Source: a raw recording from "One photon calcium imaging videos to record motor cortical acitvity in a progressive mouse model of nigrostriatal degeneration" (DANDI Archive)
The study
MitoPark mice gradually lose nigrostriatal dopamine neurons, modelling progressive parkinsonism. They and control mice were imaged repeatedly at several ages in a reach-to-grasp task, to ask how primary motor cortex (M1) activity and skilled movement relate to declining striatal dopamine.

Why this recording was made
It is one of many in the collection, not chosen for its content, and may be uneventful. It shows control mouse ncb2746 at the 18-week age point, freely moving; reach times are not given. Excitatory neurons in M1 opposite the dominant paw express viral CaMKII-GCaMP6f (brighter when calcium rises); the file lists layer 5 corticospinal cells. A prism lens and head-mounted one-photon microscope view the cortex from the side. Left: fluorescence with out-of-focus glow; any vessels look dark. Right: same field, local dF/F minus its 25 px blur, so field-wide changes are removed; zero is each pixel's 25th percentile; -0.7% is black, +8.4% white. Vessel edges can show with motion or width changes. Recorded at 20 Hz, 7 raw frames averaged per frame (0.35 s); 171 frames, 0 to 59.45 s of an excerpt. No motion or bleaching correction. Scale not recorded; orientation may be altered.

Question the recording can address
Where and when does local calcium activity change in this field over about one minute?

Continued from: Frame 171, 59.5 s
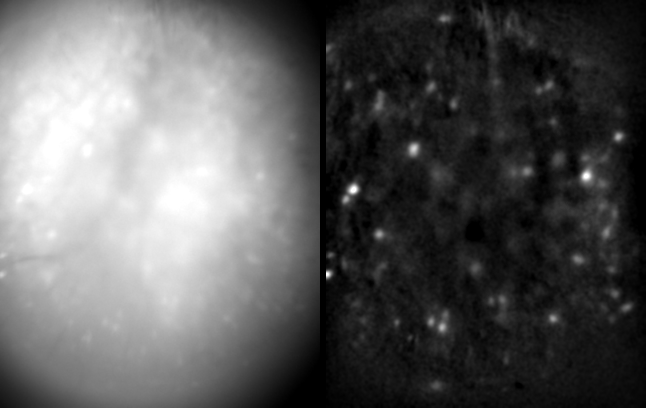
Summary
Excitatory M1 neurons, possibly corticospinal cells, convert synaptic input into spikes. Calcium then enters through voltage-gated channels and brightens GCaMP6f, and the signal dims as calcium is cleared. In this freely moving control mouse, a small, changing set of neurons was active throughout, and no single wave crossed the local signal.

At 0 s a few dozen spots were lit, and activity passed between individual cells until about 10 s. Packed neurons at the upper flank then fired almost together (about 13.6 to 15 s). Activity moved to the opposite edge near 24 s, the centre by 28 s, the flank near 36 s and its upper end at 38.8 s. It reached the opposite edge again by 44 s, the flank by 47 s, and the opposite side from about 50 s. From 54 s, strong bursts on the opposite side overlapped with further flank recruitment. After about 48 s more cells were strongly lit at once (about 16 to 20, against 11 to 14 before). By 59.5 s the strongest bursts were weakening as small groups lit and the raw glow rose. Most bursts rose in about 1 to 2 s and decayed with a time constant near 1.7 s. Some cells stayed bright for much longer, probably through repeated firing.

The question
The movie answers this partly. Local calcium activity changes continuously, cell by cell, across the whole field. It recurs most often along the flank, which held about a third of the detected transients, with separate episodes in the centre, lower field and opposite edge. The 0.0, 17.5, 39.2, 49.3 and 59.5 s frames share at most two strongly active cells between any pair. Many of the strongest cells also appear in the raw view with the same time course, favouring calcium over vessel artefacts.

Field-wide change is removed from the local signal but visible in the raw glow. It fell about 6% in the first 9 s, was high from about 15 to 25 s, lowest near 29 s, and rose to its maximum at the end. Its source, neuropil, blood volume or focus, is not separable here.

Onsets are limited to about 0.35 s. Uncorrected motion, mostly under half a pixel, still makes faint spots and the top vessel streaks unreliable. Because most decays look alike, a gradual dimming alone does not show that a cell kept firing. Cell type, cortical layer and any link to reaching cannot be determined, and this control recording alone cannot show any effect of dopamine loss.

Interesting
1. Touching neurons take turns, as on the flank at 37.4 to 38.1 s, and one of them fires again before a third touching cell joins at 41.6 s. Near neighbours a couple of cell widths apart do the same at 49.3 to 52.5 s. They may receive different input or have different thresholds. I am fairly confident they are separate cells, because both were visible together, but unsure of the cause. Motion correction, source extraction and two-photon imaging with paw tracking would test this.

2. Small neighbouring groups light within about a second, then fade at different rates (upper flank, 13.6 to 15 s; flank, 46.2 to 48.3 s). Rises coincide more than in time-shifted traces only for cells within about three cell widths, and not beyond. This could reflect shared drive to local ensembles, but scattered light acts over the same distance, so confidence is low to moderate. In layer 5B during a lever task, cells with different response types were intermingled, with no clustering found (PMC9620742). Two-photon imaging and repeat membership across reaches would test it.

3. The lower central neuron has three long episodes: it is bright from about 20 to 25 s, climbs again to 44.4 s, dims, and peaks once more near 50.8 s before a slow decline. Two other lower neurons climb over several seconds to peaks near 56 s as it falls. These cells may encode slow behavioural variables, such as posture, each in its own way. Confidence is moderate for sustained firing and low for its meaning. Spike recordings with video, plus retrograde spinal labelling to identify the cells, would test it.

